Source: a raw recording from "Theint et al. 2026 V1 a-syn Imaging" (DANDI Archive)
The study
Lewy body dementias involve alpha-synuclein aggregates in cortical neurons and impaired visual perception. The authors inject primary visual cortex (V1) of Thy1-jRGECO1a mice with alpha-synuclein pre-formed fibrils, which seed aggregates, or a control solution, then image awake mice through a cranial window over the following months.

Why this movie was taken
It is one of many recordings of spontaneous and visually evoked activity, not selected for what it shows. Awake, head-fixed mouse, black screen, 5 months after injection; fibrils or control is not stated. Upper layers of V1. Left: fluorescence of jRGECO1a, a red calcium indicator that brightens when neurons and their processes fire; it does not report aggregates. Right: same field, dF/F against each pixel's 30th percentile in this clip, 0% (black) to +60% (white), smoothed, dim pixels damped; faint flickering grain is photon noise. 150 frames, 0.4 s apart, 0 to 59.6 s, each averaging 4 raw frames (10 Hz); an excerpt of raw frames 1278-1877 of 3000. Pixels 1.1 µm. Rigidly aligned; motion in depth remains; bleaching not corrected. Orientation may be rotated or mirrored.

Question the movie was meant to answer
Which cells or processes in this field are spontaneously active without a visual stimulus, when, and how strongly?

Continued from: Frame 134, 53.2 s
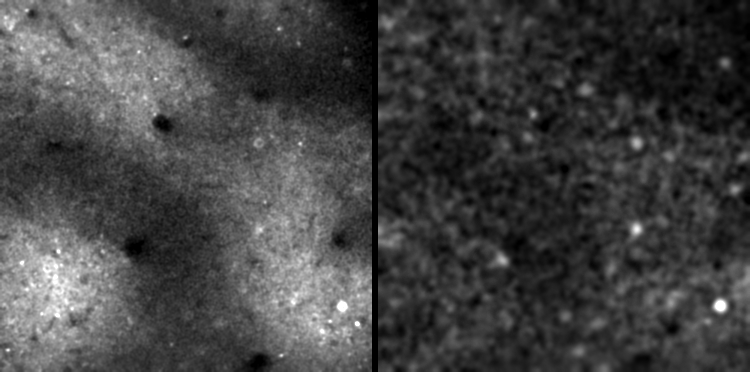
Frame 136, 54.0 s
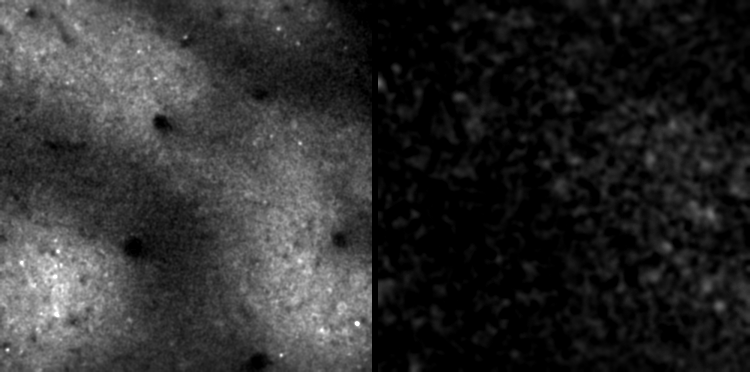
The neuron low in the neuropil opposite the brightest patch now passes the persistence test for a burst. Its dF/F holds a fixed position, still near the ceiling at 53.6 s and down to about a third at 54.0 s, while the filled disc in raw fluorescence becomes a bright ring at 53.6 s and a faint one at 54.0 s. A signal held for two frames is longer than this indicator alone would give, so the soma probably kept firing into the second frame and then cleared its calcium. The punctum beside it stays constant, which argues against motion.

The two strong sources higher in the same neuropil fall by roughly half at 53.6 s and are faint at 54.0 s, ordinary decays for brief bursts. A weaker source above the side vessel appears at 53.6 s and is still raised at 54.0 s, perhaps modest firing.

The broad neuropil rise weakens from 11% to 8% by 53.6 s and is about 1% at 54.0 s, lingering most in the opposite neuropil. The resting pattern is unchanged, so shared input has probably subsided, last where the strongest cell fired.

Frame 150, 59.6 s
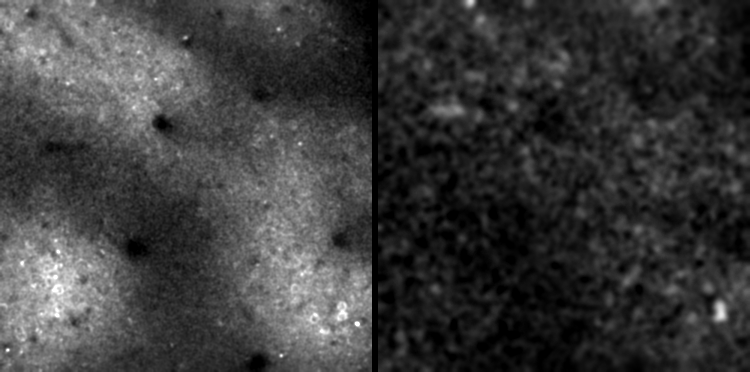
Two adjacent pyramidal neurons low in the neuropil opposite the brightest patch begin to fire at 59.6 s, while neuropil dF/F rises to about 8% as shared input would allow. Their touching rings brighten into one elongated, near-ceiling source. The upper ring sits where the neuron active at 53.2 s was, so that cell is probably firing again, now with a neighbour about 11 µm away. Nearby puncta are unchanged, which argues against refocusing, but the clip ends before the decay can be seen.

Before this, activity switches between regions. At 56.8 s several soma-sized cells fire in the upper neuropil; one had started at 56.4 s and two last into 57.2 s. At 58.4-58.8 s a cell near the brightest patch's outer edge nears the ceiling, and at 58.8-59.2 s two in the opposite neuropil stay strong for both frames while others flash more briefly. These staggered groups last too long for single bursts, so firing probably continues within each.

The diffuse signal dips about 5-6% below baseline at 56.0 and 57.6 s with the resting pattern well matched, so these are probably lulls between regional bouts. Spontaneous activity here is sparse, intermittent and regionally alternating.

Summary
In this patch of awake V1, jRGECO1a reports calcium entering excitatory neurons as they fire or receive synaptic input. Most signal comes from neuropil, with sparse ring-shaped profiles that are probably pyramidal somata. Without a visual stimulus, the diffuse signal swings between rises of about 7-11%, for example at 0.8, 8.4, 11.2, 18.4, 22.8, 28.8, 33.2, 36.8, 40.8 and 53.2 s, and dips of 5-15% below baseline, for example at 4.8-5.2, 9.2, 14.0, 20.4, 42.4, 48.4 and 57.6 s. In the dips the resting puncta and vessels keep their place and the puncta their brightness, so they are probably lulls in shared neuropil activity and not depth shifts, though very small ones cannot be excluded. Some rises recruit many cells, as at 10.8-12.0 s, first in the upper neuropil, then in the opposite neuropil; others recruit few. Between them single neurons fire in turn, usually for one to three frames. Two adjacent cells brighten as the clip ends.

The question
Largely answered. Soma-sized cells fire sparsely and intermittently in all three bright regions, often to the +60% display ceiling, over a weaker neuropil signal. A typical strong event keeps about 40% of its peak after 0.4 s, as expected for an indicator that halves in 110-180 ms in Thy1 lines (PMC6181368), so single-frame events can be real. The clearest cases are low in the opposite neuropil (53.2-54.0 s, again at 59.6 s), beside the upper vessel (31.2-32.0 and 34.0-34.8 s), in the outer upper neuropil (34.8-35.6 s) and on the inner margin of the opposite neuropil (7.6 and 8.4 s). Motion in depth is best supported at 0.4-1.2 s and mildly at 28.4-33.6 s, so events there are less certain. Amplitudes above the ceiling, spike counts and any effect of fibrils cannot be judged.

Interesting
1. Neighbouring somata sometimes brighten together or in sequence, as above the upper vessel at 22.8 s, in the upper neuropil at 49.2-49.6 s and low in the opposite neuropil at 59.6 s. They may share input; confidence is low to moderate. Repeated longer recordings with a calcium-independent structural marker could test this.

2. Broad neuropil rises often involve few somata, as at 18.4 and 40.0 s. Input may stay mostly subthreshold, or axons from cells outside the plane may contribute; in other V1 work neuropil fluctuations are highly coherent across the cortical surface (PMC5519560). Confidence is moderate. Pupil and running records, with dendritic imaging or local field potentials, would help.

3. Some bright puncta, including one beside the cells active at 59.6 s, stay bright throughout. They could be lysosomal indicator, which accumulates in these lines (PMC6181368), lipofuscin or processes in cross-section. Their stability is fairly certain, their identity unknown. Multi-wavelength imaging and matched histology, including phospho-synuclein staining, could identify them.

